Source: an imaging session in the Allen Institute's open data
# One neuron moves the spout, and its neighbours notice

A thirsty mouse had one neuron in its motor cortex wired to a water spout. Whenever the cell brightened, the spout came closer. After an early slump the cell came to burst twice as often, while its recorded neighbours as a group gained nothing.

The cell was no blank switch, though. It also burst when the mouse resumed licking, and it was often active again seconds after a drink, which gave the next trial a head start. Beside it lay a tightly knit group of six cells that were most active when the tongue worked at a dry spout. That group answered a single step of the spout within about a tenth of a second, even when no real burst lay behind the step. The command and the news of its result were carried largely by different cells in the same patch of cortex.

## The circuit and the task

The cells lay 125 micrometres deep in primary motor cortex, in upper layer 2/3, of a four-month-old male mouse. This layer receives input from sensory cortex and thalamus and passes activity down to the output neurons of layer 5. The mouse carried the calcium indicator jRGECO1a under the Thy1 promoter, which labels mainly excitatory pyramidal neurons (Dana and colleagues, 2018). It had also been prepared for labelling noradrenaline neurons, but nothing here measures them.

Nineteen cells chosen by the experimenter were followed at 19 frames per second for 27.5 minutes. One, the conditioned neuron, controlled the spout. Each trial began with the spout pulling back, followed by a tone. The cell then had 10 seconds to bring it in by nine steps of about 0.7 mm, after which a lick released water. Steps came when the cell's brightness passed a fixed threshold, faster the brighter it was, and they trailed its signal by about 70 ms. After a reward, the next trial waited two seconds for drinking and then until the cell had been quiet for half a second. The mouse earned water on 121 of 161 completed trials.

Activity is given below as percent brightness above a cell's baseline, and changes as points on that scale. Resting cells read 5 to 10%, and each signal includes some glow from surrounding fibres. Shading and error bars in the figures show standard errors. All measurements come from this one session in one mouse.

## One cell doubled its bursts

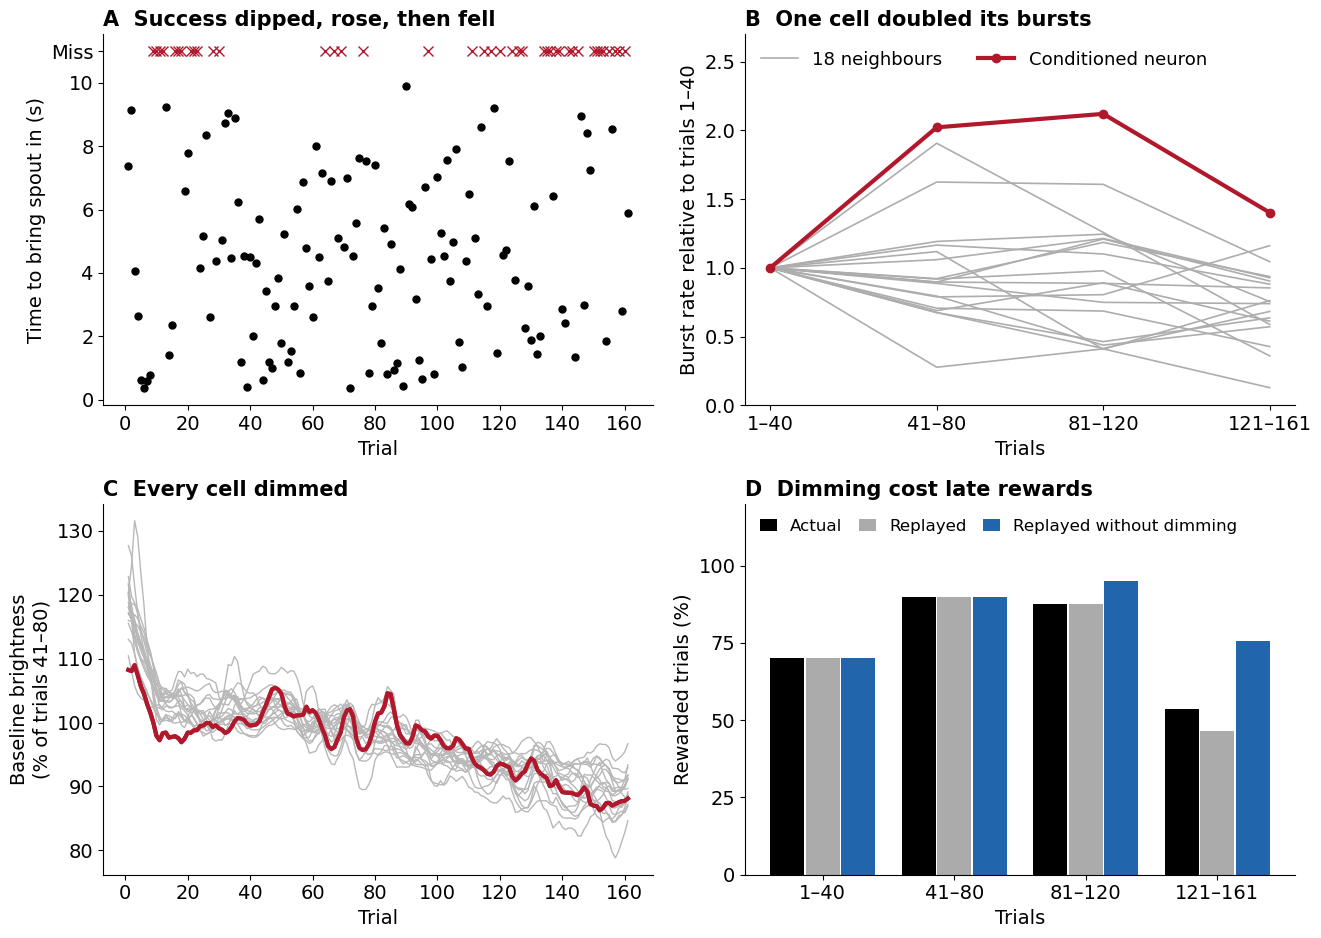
Success rose from 70% in the first 40 trials to 89% in the next 80, which included part of a run of 33 straight rewards (panel A). The conditioned neuron went from 6.2 to 13.0 bursts per minute, counting as a burst a transient that reached 50% above baseline. That is a 2.1-fold rise, with a 95% interval of 1.6 to 3.0. Burst size hardly moved, staying near 75%. The cell produced the same event more often.

Its neighbours as a group did not follow (panel B). Their burst rates changed by factors of 0.3 to 1.6, with a median of 0.85, and the two largest gains came from cells that seldom burst. The two cells most closely correlated with it gained only 13% and 22%. Average activity rose by 5 points in the conditioned neuron and by less than 1 in any neighbour, which argues against a general rise in arousal. Nor was the rise just a by-product of more drinking, because bursts during the wait for the spout also rose, from 5.4 to about 13 per minute.

Selective conditioning of single motor cortex neurons is well established (Fetz, 1969; Hira and colleagues, 2014; Prsa and colleagues, 2017). It is usually attributed to reward strengthening the inputs, or the circuit states, that had just made the cell fire. One result here cautions against calling the change new learning. The first eight trials were all rewarded, four of them in under a second, helped a little by the cell being 8% brighter at the outset (panel C). It was already bursting 9.5 times per minute, before slumping to 4.3 in trials 9 to 30. Much of the doubling was a recovery from that slump, and the mouse may have been regaining a skill it already had.

## The conditioned neuron is active when licking restarts

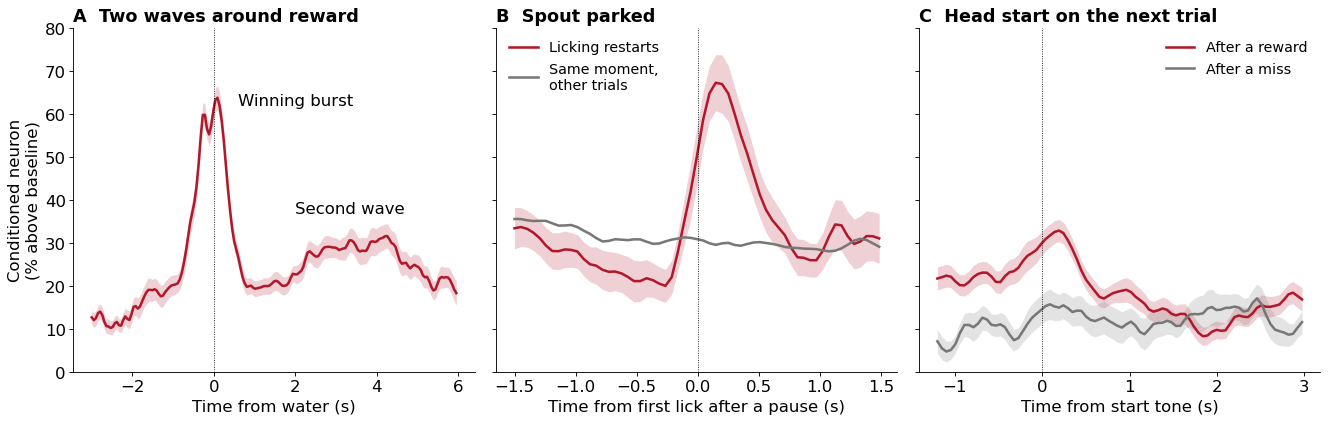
Around the reward the cell fired, on average, in two waves (panel A). The first began with the winning burst, which the task guarantees, but peaked about 0.1 seconds after the water, when the spout had already arrived. Activity then fell to about 20% during the first second or two of drinking, and climbed again to about 30% between two and five seconds after the water. By then the spout was parked at the mouth and could not be moved. Of the cell's 275 bursts, 87 came in this parked period. They earned nothing, and they could delay the next trial.

Pauses in drinking show what some of these bursts were about. On 37 occasions the mouse stopped licking the parked spout for at least a third of a second and then resumed. The conditioned neuron rose by 37 points at the restart, against no change at matching moments in other trials (panel B; p < 0.001). The rise began about 0.15 seconds before the tongue touched the spout and peaked about 0.15 seconds after. No neighbour rose by more than 7 points. The cell was much less active during steady licking at the same spout, so it seems to mark the start of a bout or the mouth movement that opens one.

This is only part of its repertoire. Detected restarts account for 23% of the parked bursts. The cell also rose little, by 6 points, when the mouse began licking a spout that had not yet arrived, although such bouts stayed dry precisely because the cell was weak.

Work in monkeys suggests that animals control single neurons by drawing on their natural movements (Hwang and colleagues, 2013). My guess is that this mouse did the same, and drove the cell by getting ready to drink. The lick sensor records only contact, so jaw movements and licks into the air would have gone unseen.

## Trials after a reward had a head start

The next tone came a median of 4.5 seconds after the water, during the second wave. Just before a trial began, the conditioned neuron stood at 22% if the last trial had been rewarded and at 10% if it had failed (panel C above). The compulsory half second of quiet did not prevent this, because the cell came back up before the tone.

The spout therefore made 3.3 of its nine steps in the first second after a rewarded trial, against 1.4 after a miss. Up to half of that gap reflects good and bad stretches of the session. The rest holds within runs of 20 trials (p = 0.002), though only marginally within runs of ten. Wins in under two seconds occurred on 29 of 120 trials after a reward and on 2 of 40 after a miss. The fastest successes, which look most like expert control, thus probably leaned on activity left over from drinking.

The head start has two limits. It did not demonstrably change the final outcome: success was 80% after a reward and 60% after a miss, but slow swings in performance can explain that difference (p = 0.31). Nor did it clearly grow as the mouse improved. It was 3.5 steps in the first 40 trials, or 2.5 without the bright opening eight, and 3.7 in the next 80. The cell did become better at bursting later in the trial. Beyond the first two seconds, the rate of winning rose from 0.11 per second in the first 40 trials to about 0.2 in the next 80.

One possible source of the head start is the mouth activity of a mouse that has just drunk, although it was no larger when the mouse was still licking as the last trial ended. The cell also rose by 7 points as the spout pulled back, so part may be a reaction to losing the spout. A lasting reward signal could contribute too.

## Neighbours distinguish seeking water from drinking it

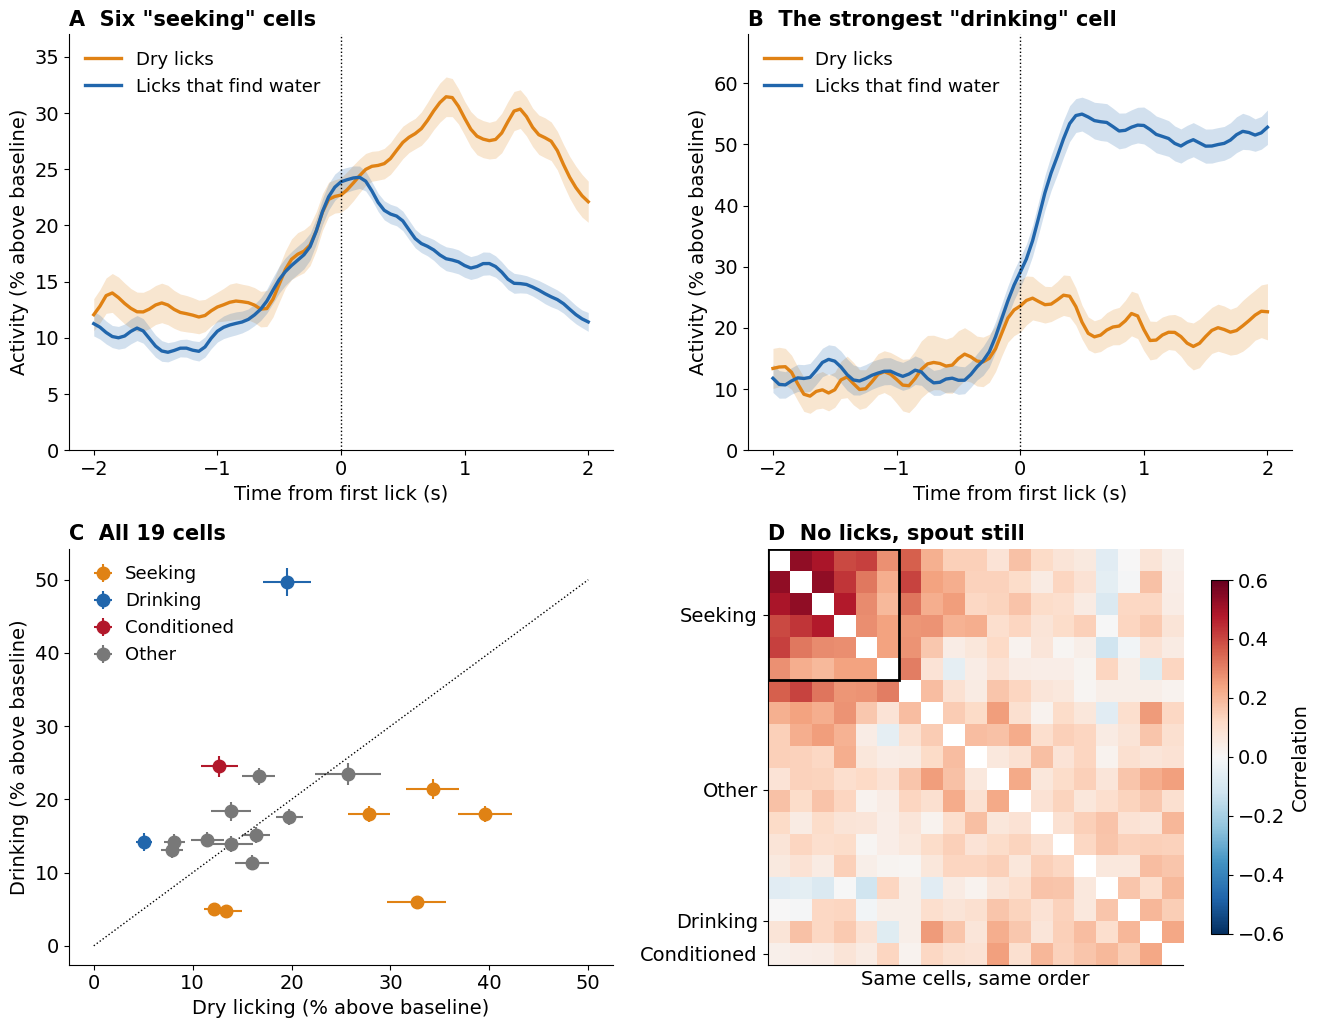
The tongue could reach the spout a few steps before it arrived, so the mouse sometimes licked it dry. Sustained dry licking occurred on 38 trials, at 5.8 licks per second, close to the 6.3 of drinking. The rhythm was nearly the same, but the cortex was in a different state.

Six of the 19 cells preferred dry licking. I call them seeking cells, as a description only. Together they averaged 26% during dry licking, 12% during drinking and 8% at rest. They began to rise about half a second before the first contact, usually while the spout was stepping closer, and they rose equally whether or not water was coming. About 0.3 seconds after the first lick their paths split (panel A). Without water they stayed active, even with the spout still, and with water they fell away although the tongue kept going. Two of them dropped below their resting level during drinking.

Two other cells preferred drinking. The stronger one held a plateau of 50% for seconds while the mouse drank, against 21% during dry licking (panels B and C). All eight preferences held in the 26 trials that contained both kinds of licking, so they do not come from comparing early trials with late ones. The 18 neighbours together told dry licking from drinking with up to 98% accuracy in held-out parts of the session.

Brain movement is an unlikely cause. Cells changed in opposite directions, the lick rhythm shook no cell's signal by more than 2 points, and the brain's average position differed by less than a micrometre between the two states.

The drinking pattern was not fixed. Five cells changed their drinking response over the session, three up and two down. The weaker drinking cell faded from 25% to 7%, while one seeking cell grew from 14% to 34%. Their resting levels and the lick rate stayed about the same. Waning thirst or a shift in tongue posture could be responsible.

Neurons in the tongue and jaw region of motor cortex are known to encode the direction of licking (Mayrhofer and colleagues, 2019). The simplest reading here is also a motor one: seeking cells accompany reaching with the tongue, and drinking cells accompany lapping and swallowing. They could instead signal that water is still awaited. A dry spout was always a slightly more distant spout, so this session cannot separate the two. Seeking cells were still at 24% with the spout just one step short, but that rests on five episodes.

## The seeking cells respond to the spout's movement

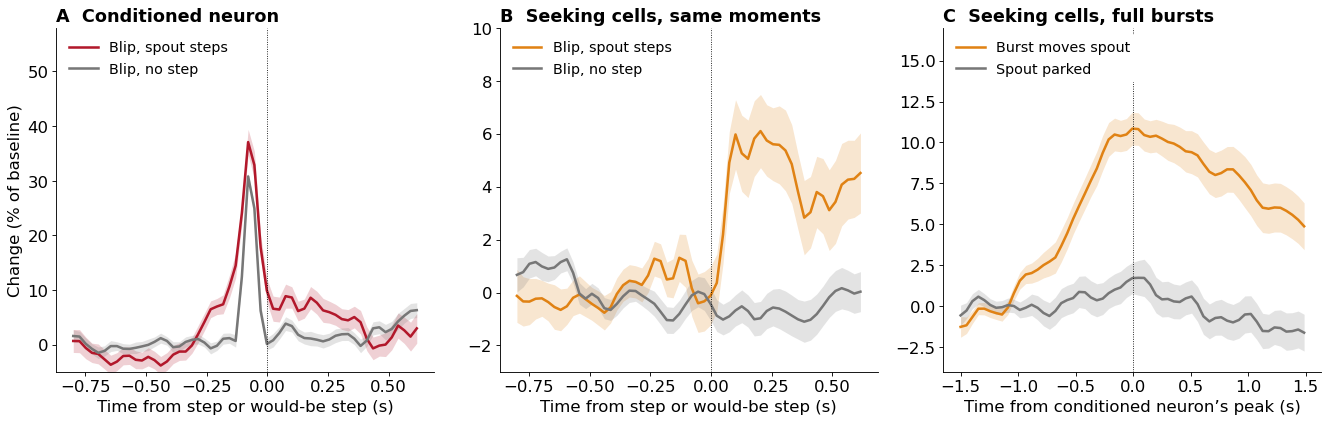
In a closed loop it is hard to tell whether a neighbour helps to produce the command or responds to its result. Noise supplied something close to a natural experiment. The threshold was low enough that a single bright frame could trip it, and about 14% of all steps came from such lone frames. Now and then the spout therefore moved once, with no full burst behind it.

There were 70 isolated steps with no licking around them. They can be set against 174 slightly smaller blips in the conditioned neuron's signal that did not move the spout (panel A). After a step, the seeking cells rose abruptly within about 0.1 seconds and averaged 4.6 points higher over the next half second. After a blip without a step they changed by −0.6 points (panel B; p < 0.01). The response was just as large, 4.5 points, for the 50 steps set off by one frame alone. Even these often rode on a small real rise in the conditioned neuron, but the response was no weaker when that cell was quietest.

Four of the six seeking cells carried most of the response. Two cells outside the group also responded, one as strongly as any seeking cell. The signal far outlasted the roughly 40 ms movement of the motor, so it was not a brief shaking of the image.

The group also tracked progress. With no licking, and with time in the trial held constant, it was 0.8 points more active for each step the spout had come closer (95% interval 0.5 to 1.3).

Full bursts agree. When a burst of the conditioned neuron moved the spout, the seeking cells rose by 11 points. When an equally tall burst came with the spout parked, they changed by about 1 (panel C). The conditioned neuron thus seems to have little direct hold on them. This comparison is weaker than the first, since drinking itself damps the group. The group also began rising before the burst peaked, which could reflect earlier steps or shared preparation.

Movement in the other direction was noticed too. When the spout pulled back to start a trial, eight of the 19 cells rose by 5 to 15 points, among them four seeking cells and the conditioned neuron itself. Five of the eight had begun before the tone sounded. Their response therefore does not simply mean that things are going well.

The probable route is the sound or vibration of the motor, or the touch of the spout on the face, relayed to motor cortex directly or through a quick orienting movement. Whether this feedback helps to teach the conditioned neuron is a guess. It does arrive nearby, and quickly.

## The seeking cells stay together when nothing happens

No cell traces were available from the rest period before the task. The task itself, however, held 262 seconds with no licks, no recent water and a motionless spout. In those stretches the six seeking cells still rose and fell together (panel D of the seeking and drinking figure). Their mean correlation with each other was 0.36, against 0.13 with the remaining cells. Random sets of six almost never did as well (p < 0.001). A seventh cell joined these fluctuations although it had no preference for dry licking.

The conditioned neuron stood outside this group, with a mean correlation of 0.06. Its closest partners, each at a little under 0.25, were the strong drinking cell and a cell with no preference. In silence, then, it leaned only weakly towards drinking.

The group is not one cell seen several times, since no two signals shared appreciable frame-to-frame noise. Allowing for measured brain motion, or for a glow common to the whole field, lowered its correlation only to 0.32. Shared input or mutual connections probably bind these cells. Small unrecorded movements of the face could be that shared input, because up to 12% of a seeking cell's resting variation went with small movements of the brain.

## Dimming explains much of the late decline

In the last 41 trials success fell to 54%, which looks like a mouse that has had enough. Yet when the spout did arrive, the mouse still collected water in a median of 0.13 seconds and licked as fast as ever.

Meanwhile every cell had dimmed, by 5 to 15% since trials 41 to 80 (first figure, panel C). The threshold stayed where it was. In the middle of the session the conditioned neuron had to rise 40% above its baseline to move the spout. In the last 41 trials it had to rise 56%.

Replaying the cell's signal through an approximation of the task's rule reproduces 97% of the real outcomes. With its earlier brightness restored, the same late activity would have won 29 to 32 of the last 41 trials instead of 22 (panel D). Dimming, probably from bleaching or a slow optical change, thus accounts for half to two-thirds of the decline. It does not account for the early failures, when the cell was as bright as in its best period.

The remainder appears to be biological. Measured against its own baseline, the cell slowed from 13.0 to 8.6 bursts per minute, and its head start after a reward shrank. Satiety may have contributed. The loop may also have fed on itself: a dimmer cell wins fewer drinks, and fewer drinks mean less of the activity that launches the next trial.

## What this suggests about the circuit

In this session a cell tied to the start of licking was given control of the spout, and it came to burst more often without taking its partners along. A separate group responded to the spout's movements and stayed active while the tongue found no water. My interpretation is that the task borrowed an existing circuit for finding and taking water. Filming the tongue while moving the spout independently of the neuron, and sometimes withholding water at full approach, would show how much of that circuit encodes movement and how much encodes outcome.

